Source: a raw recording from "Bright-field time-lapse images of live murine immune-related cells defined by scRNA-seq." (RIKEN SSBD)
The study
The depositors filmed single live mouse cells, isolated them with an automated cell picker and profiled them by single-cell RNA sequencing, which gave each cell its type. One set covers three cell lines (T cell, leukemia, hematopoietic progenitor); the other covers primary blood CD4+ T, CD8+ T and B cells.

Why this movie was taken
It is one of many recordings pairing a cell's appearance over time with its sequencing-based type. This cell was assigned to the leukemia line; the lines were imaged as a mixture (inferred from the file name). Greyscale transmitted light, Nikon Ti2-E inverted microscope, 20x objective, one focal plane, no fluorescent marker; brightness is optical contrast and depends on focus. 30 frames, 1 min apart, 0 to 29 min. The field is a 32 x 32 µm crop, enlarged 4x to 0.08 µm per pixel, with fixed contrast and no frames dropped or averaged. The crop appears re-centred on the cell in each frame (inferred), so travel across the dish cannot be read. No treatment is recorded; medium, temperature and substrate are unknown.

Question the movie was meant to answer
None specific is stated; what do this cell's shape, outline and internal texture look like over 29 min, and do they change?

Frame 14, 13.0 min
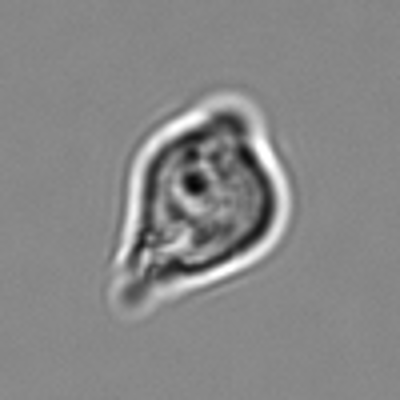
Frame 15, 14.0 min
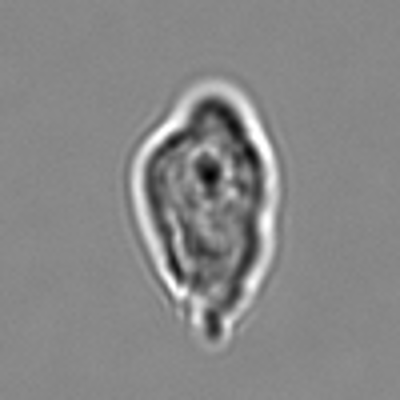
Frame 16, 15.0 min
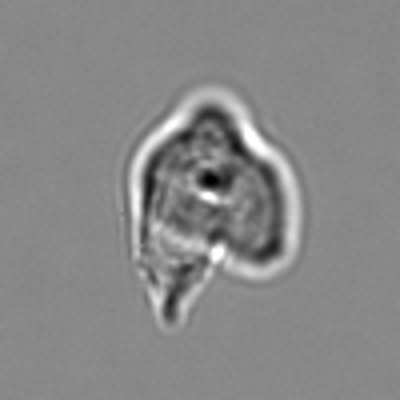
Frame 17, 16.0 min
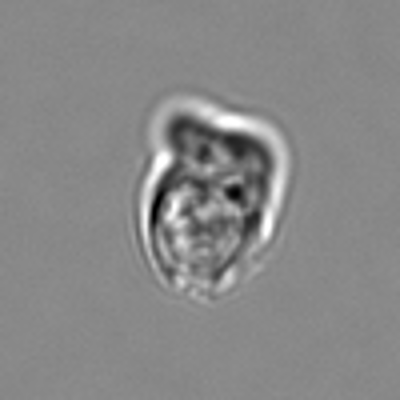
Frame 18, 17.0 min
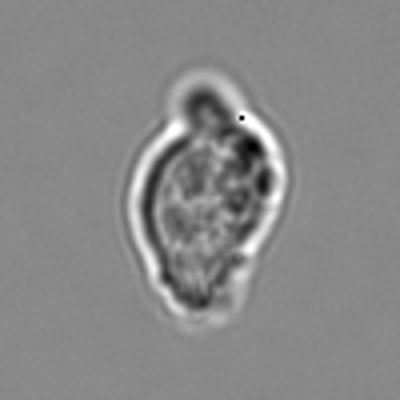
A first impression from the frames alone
The dark rear material crosses the cell from one flank to the other in about five minutes, as if the cell rolled about its long axis. The dark material lies near one flank at 11-12 min, is near the front-tail axis and sharp at 13-15 min, lies about 3 µm past the axis at 16 min, and lines the opposite flank at 17 min. The crossing goes one way while the tail stays at the same end. The notes treat each change as focus, deformation or rearrangement and never join them. Inference: a roll about the long axis would carry an off-axis body across the view, and could also expose the side lobe at 15 min and alter the tail notches. Cytoplasmic flow is the main alternative. If it is a roll, several 'remodelling' events would be partly changes of viewing angle. The identity of the body from frame to frame, especially 16 to 17 min, is assumed.

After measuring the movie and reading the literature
Dark granules change sides; rolling not shown
In one crawling leukemia cell, dark material near the tail passes from slightly left of the midline to the right side, mostly within two minutes, but nothing shows that the cell rolled over, and turning of the cell under uneven lighting may explain part of the longer change.

What is missing comes first: no depth stack, surface mark or sampling finer than a minute exists, so a roll cannot be tested directly. The claim rests on one event in one cell, and 0 of 5 other movies repeat it (only one was trackable).

This leukemia cell crawls with a blunt tail knob and changing protrusions. Near the tail lies dark material, probably granules or vesicles (inference; no label). The first reader saw it cross from flank to flank in five minutes, as if the cell rolled about its long axis.

A change of side is there. The main body lies about 1 µm to one side at 9-13 min, on the axis at 14-15 min and at +1.9 µm at 16 min; dark blobs lie at +2.5 to +4.6 µm at 17 min. A measure that needs no tracked body agrees: rear darkness is on one side in 14 of 14 frames at 0-13 min and on the other in 15 of 16 at 14-29 min, and the 15 to 17 min change is the largest of 28. With a deeper cutoff the early frames are less consistent.

Two corrections follow. The body did not start clearly at a flank, and most of the displacement falls in two intervals, the last of which is not a track: one compact body becomes several unlike blobs.

Raw image geometry could produce part of it. Darkness tends to lie up-right in the image in 24 of 30 frames while the cell turns, and two round T-line cells also show a fixed bias. Uneven lighting plus turning may therefore explain some of the slow change. It does not predict the 15 to 17 min jump, when the axis has the same direction at both ends.

A roll fits the timing poorly: a long pause, then 60-90 degrees in two minutes. Between 14 and 15 min the right contour moves out by nearly 2 µm while the body hardly moves, although the contour was almost as far out at 13 min, so this mark is weak. Lobe side predicts the next shift (rho 0.51), but a moving midline could create that. Rear contents shifting as the cell reshapes is my preferred reading, at about even odds. Lost identity through focus is next, since fine texture drops at 17 min.

The record says nothing on this, and no paper for the dataset was found. Rear lysosomes in migrating T and dendritic cells are known. The nearest opened work on rotation, in fish keratocytes, is wheel-like and shown in 3D. What is left is one unlabelled change of side, of low interest.

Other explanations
1. Different bodies in and out of focus, identity lost at 16 to 17 min (about 25%). For: no matching successor at 17 min; fine texture 1.28-1.46 at 13-16 min versus 1.10 at 17-18 min. Against: the shift is also seen without tracking a body, though new blobs coming into focus could cause that too.

2. In-plane turning of the cell relative to a fixed image direction of darkness, by lighting or a lab-fixed asymmetry (about 17% as the main cause; it probably contributes to the slow 0-14 min part). For: up-right in 24 of 30 frames, and fixed bias in both round T-line cells. Against: the bias direction differs between movies, it predicts no 15 to 17 min jump, and a compact body moving +1.7 µm is not shading.

3. Whole-cell roll about the long axis (about 8%). For: the tail stays at one end during the side change, and loss of fine texture at 17 min would fit a change of depth. Against: with R about 4.6 µm the body must stay between about -14 and +3 degrees for 9-15 min, then turn 60-90 degrees in two minutes; a constant roll from a flank at 11 min does not fit. Body contrast is similar at 12-17 min (-126 to -135, near the display floor, so weak). The 14 to 15 min contour change without body motion argues against a rigid roll, but one frame pair and shape change make it weak. No depth data: not excluded.

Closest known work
Nearest opened: PMC12582641 (passages), rotation of the cell body in crawling fish keratocytes, shown with particles, surface beads, nucleus and 3D stress fibres. Same: rotation during crawling, read from particle motion. Differs: wheel-like roll with stress fibres nearly perpendicular to migration, another cell type, shown in 3D.

PMC6050267 (abstract only): keratocyte stress-fibre wheel; same differences.

PMC13503823 (passages opened): endo-lysosomes gather at the uropod of migrating mouse CD8+ T cells. Same: rear organelles in an amoeboid immune cell. Differs: labelled; no side-to-side crossing in the passages read.

PMC8184920 (passages opened): lysosomes in the rear of migrating dendritic cells, 1-min imaging; same and different as above.

PMC11094012 (passages opened): review of organelle positioning in amoeboid cells with competing fronts; does not describe this event.

PMC9090490 (abstract only): 3D T cell shape dynamics; no long-axis roll in the abstract.

Left as new: only that one unlabelled cell showed one change of side of its rear dark material; a leukocyte roll is not established.

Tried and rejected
LoG blob detection: mostly found the cell rim and isolated the body only at 13-16 min, so no identity link. Rigid in-plane registration: peak correlations 0.41-0.71, too much deformation, and no test of an out-of-plane roll. Body width and contrast as a depth cue: near the display floor and mixed with neighbours. Lobe side as predictor of the shift: rho 0.51, but confounded by the moving midline, so not used as support. Nucleus-versus-granule exchange by eye: not measured, not used.

